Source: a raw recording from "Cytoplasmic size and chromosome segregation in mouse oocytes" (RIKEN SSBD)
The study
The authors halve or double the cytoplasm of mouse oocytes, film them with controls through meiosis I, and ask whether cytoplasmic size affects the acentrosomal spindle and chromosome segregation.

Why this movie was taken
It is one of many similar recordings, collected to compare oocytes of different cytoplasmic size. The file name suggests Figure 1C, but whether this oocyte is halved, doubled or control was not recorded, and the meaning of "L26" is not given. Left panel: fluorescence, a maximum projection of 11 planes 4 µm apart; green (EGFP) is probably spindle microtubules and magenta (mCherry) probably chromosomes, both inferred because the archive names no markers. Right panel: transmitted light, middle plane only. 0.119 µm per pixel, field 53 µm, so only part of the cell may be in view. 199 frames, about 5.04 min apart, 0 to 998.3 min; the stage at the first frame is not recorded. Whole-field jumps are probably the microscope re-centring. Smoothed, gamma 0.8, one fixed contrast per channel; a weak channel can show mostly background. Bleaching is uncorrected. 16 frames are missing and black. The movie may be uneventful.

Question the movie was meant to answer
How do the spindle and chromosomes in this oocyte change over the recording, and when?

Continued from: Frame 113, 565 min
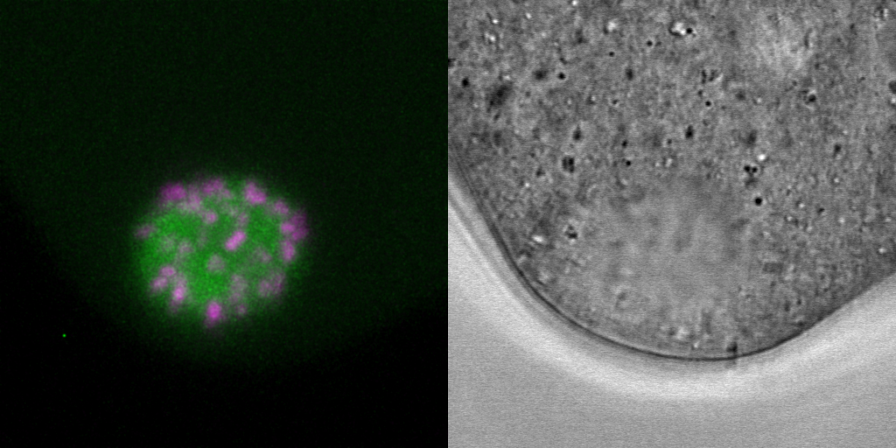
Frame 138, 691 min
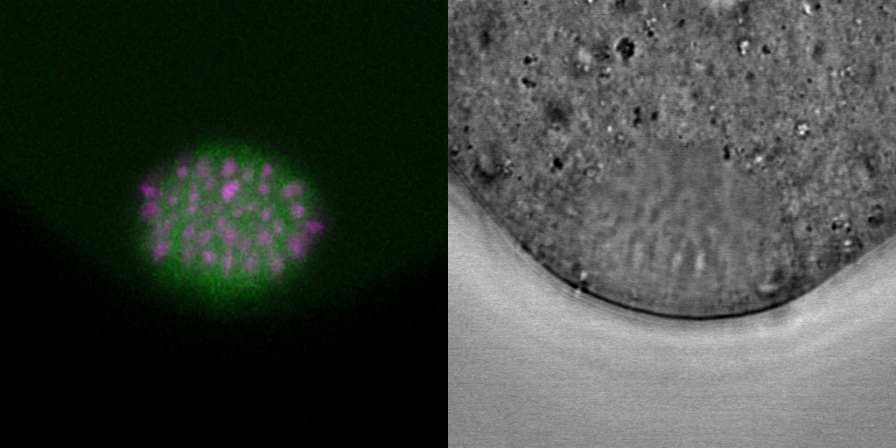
The oocyte gives its meiosis II spindle an axis, aligns its chromosomes into a metaphase II plate and then probably turns the whole spindle. By 585–595 min the near-sphere shows an oblique chromosome band with microtubules on both sides. By 605–610 min the band is edge-on across a broad-ended, barrel-like spindle about 20 µm long, pointing toward the cortex. One body lags near the deep pole; by 625 min the only straggler lies just off the plate, probably the same chromosome congressing. The plate stays about 6–8 µm thick from 610 to 661 min.

Between 661 and 676 min the chromosomes spread from this band to an ellipse, about 21 by 13 µm by 691 min. Tilting toward the viewer explains this better than dispersal: the change takes only about 15 min, the plate keeps nearly its full width, and bodies become evenly spaced and rounder. Such a turn would bring the spindle more parallel to the nearby cortex, the position mouse oocytes actively maintain at metaphase II (PMC8448345). The tilted view shows nearly 40 bodies, strengthening the doubled number. No sister separation occurs, consistent with Emi2-dependent arrest.

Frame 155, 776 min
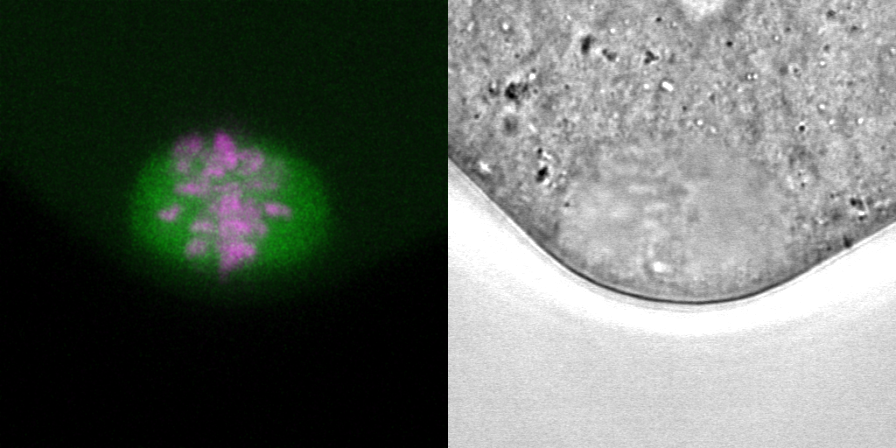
The oocyte keeps its metaphase II spindle beneath the cortex and probably swivels it until its axis lies in the viewing plane, roughly parallel to the membrane. At 706 min the chromosomes are still spread almost face-on, about 21 by 16 µm. From 746 min the bodies look elongated along one direction and microtubules show beyond them on two opposite flanks. By 776 min most chromosomes sit in a looser central band, roughly 10 µm thick, on a spindle about 24 µm long. This supports the earlier tilt reading, although some genuine realignment cannot be excluded.

Axial elongation suggests that sister kinetochores are pulled toward opposite poles. Two bodies lie about 6–7 µm from the band, one on each side, either from imperfect alignment or residual tilt. Actin forces known to hold the mouse metaphase II spindle near the cortex could permit such turning. No sister sets separate and no second polar body begins, consistent with continued arrest.

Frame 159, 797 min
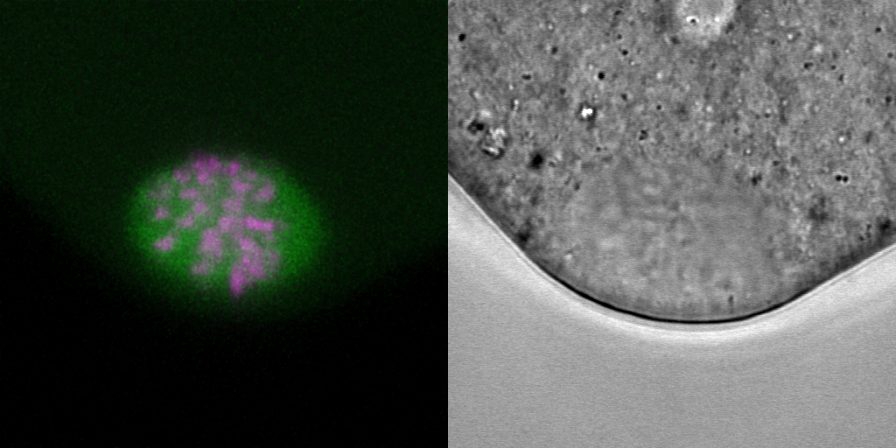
The oocyte's metaphase II spindle does not stay in the orientation it reached at 776 min; it probably tips partway back toward the viewer, with no sign of anaphase. The central chromosome band, about 10–11 µm thick at 776 min, starts to open by 787 min, and by 797 min the chromosomes span about 17 by 14–15 µm, more evenly spaced and many of them rounder. The microtubule array stays about 24 µm long with broad ends. Partial axis tilt fits these changes, but a loosening plate on this large spindle could add to them. In transmitted light, the streaked column near the spindle middle gives way to a finer, more diffuse texture, although a focal shift could contribute.

The spindle stays beneath the same cortical bulge, so probably actin holds it near the membrane while leaving its orientation free. My 776 min reading of a swivel into the viewing plane therefore described a passing position. No sister sets separate and no second polar body begins, consistent with continued arrest.

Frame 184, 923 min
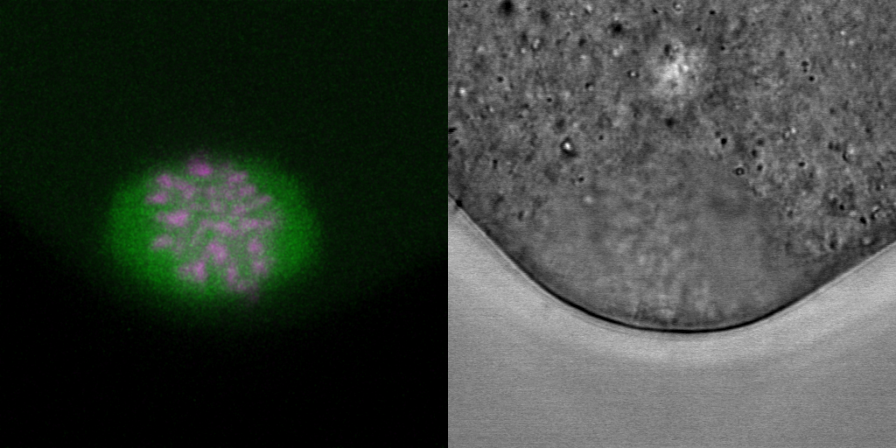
The oocyte holds a stable metaphase II plate while its spindle swivels beneath the cortex, confirming that the repeated spreading of the chromosomes is mostly a change of view. By 817 min the plate is almost face-on, a lattice of roughly 40 separate bodies over 22 by 16 µm with hardly any microtubules beyond it. That view persists at 837 min. By 882–903 min the plate is edge-on, only about 6–7 µm thick, within a broad-ended spindle 26–27 µm long. By 923 min it is oblique again, about 15 by 17 µm.

The spindle's depth from the membrane and the plate's 15–16 µm dimension perpendicular to it barely change, so the spindle probably pivots about the cortical normal, staying parallel to the membrane; this corrects my earlier "tipping". Rotation of the whole oocyte could look the same.

No clear straggler remains at 882–903 min, so alignment is tight despite the probable doubled set. Sisters stay together without anaphase, consistent with continued arrest.

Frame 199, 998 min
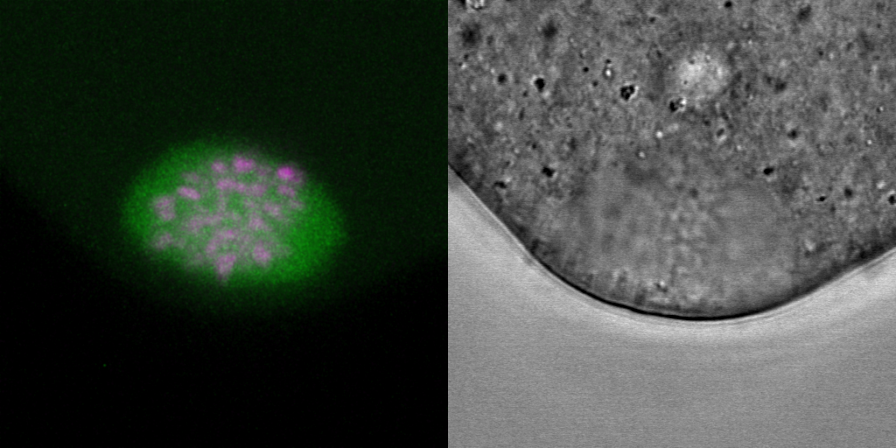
The oocyte ends the recording with an intact metaphase II spindle that is still pivoting beneath the cortex. The plate opens from oblique to nearly face-on at 948–958 min, when its separate chromosomes span about 22 by 15 µm with almost no microtubules beyond them. Rim chromosomes point outward, probably because their arms radiate from the spindle axis. In the middle plane, dots near the centre and radial streaks around them fit the same end-on view.

From 973 min microtubules reappear on opposite flanks, and by 998 min the spindle is about 26–27 µm long with an oblique plate. Its projected axis, nearly level at 923 min, now tilts by roughly 10–20°, leaving one end closer to the membrane. The projection cannot tell whether the spindle swung on through the end-on view or turned back, and rotation of the whole oocyte remains possible.

Sisters never separate and no second polar body forms, so the plate has held for over six hours since 605 min. This fits cytostatic arrest awaiting fertilization, apparently maintained despite the probable doubled chromosome set.

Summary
This oocyte completes meiosis I with one shared spindle, although it begins with two germinal vesicles, suggesting two fused oocytes. Both nuclei break down between 20 and 25 min, probably under one Cdk1 switch. Microtubules start at 30–35 min as one focus between the two chromatin clumps, link both by 45–55 min and form one mass by 81–96 min. Motors probably sort it into a bipolar, broad-ended spindle by 136–161 min, which peaks near 37 µm at 187–207 min, shortens to about 30 µm by 303 min and approaches a bulging cortex. Alignment follows slowly: a loose band by 222–242 min, tightest at 368–373 min, with stragglers at times. Homologues separate from about 424–429 min. The sets reach 33–34 µm apart by 454 min, as a furrow beside the midzone shapes a polar body, about 30 µm across while creased and about 25 µm once rounded. The furrow nearly stalls between 459 and 469 min, then thins the microtubule bridge until no link remains at 529 min; a small anucleate fragment also seems to pinch off. The oocyte rebuilds a spindle around the retained chromosomes, aligns them by 605–610 min and holds metaphase II to 998 min without sister separation, consistent with cytostatic arrest.

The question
The movie answers the timing question clearly for this oocyte, but the effect of cytoplasmic size only partly. The 0 min frame shows prophase; 96, 161 and 368 min show microtubule mass, bipolar spindle and aligned plate; 429–434 min show anaphase I; 449–529 min show polar body extrusion; 605 min onward shows metaphase II. No chromosome remains mid-spindle after 439 min, so segregation looks largely clean, but exact counts, and therefore aneuploidy, cannot be read from projections. Three sister recordings each start with one nucleus and have metaphase I spindles of about 24–26 µm, against 30 µm here; two reach anaphase roughly 460–525 min after nuclear breakdown, against about 400 min here. Their conditions, like this one's, are unrecorded, and a doubled chromosome number would confound doubled cytoplasm, so these differences cannot be assigned to size. Marker identities remain inferred.

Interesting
1. Two germinal vesicles contribute to one spindle, and their microtubules begin at a single focus between them. Organizing centres caught between touching nuclei may join the two sets before an axis forms. I am confident of the shared spindle and of roughly doubled chromosomes: the same spot counting gives about 48 here in prometaphase I and 24–26 in single-nucleus recordings. Fuse oocytes with and without enucleating one partner, vary nuclear spacing, then count kinetochores.

2. The projected chromosome band jumps from about 10 to 15 µm at 383–388 min, holds, then spreads with spindle elongation at 418–424 min, just before separation. The first step is probably mostly a turning plate, since spindle length barely changes and the middle plane shows mostly a narrower column; the second may be the earliest homologue separation. Confidence is moderate. Track kinetochores in 3D with Mad2 and securin reporters, and delay anaphase with an APC/C inhibitor.

3. The metaphase II spindle repeatedly swivels beneath the cortex, its plate nearly face-on at 817 min, edge-on at 882–903 min and nearly face-on again at 948–958 min. Cortical forces may hold its depth while leaving its azimuth free. The changing view is clear; spindle pivoting versus whole-oocyte rotation is not. Track cortical beads with the spindle, then perturb Arp2/3 or myosin II.

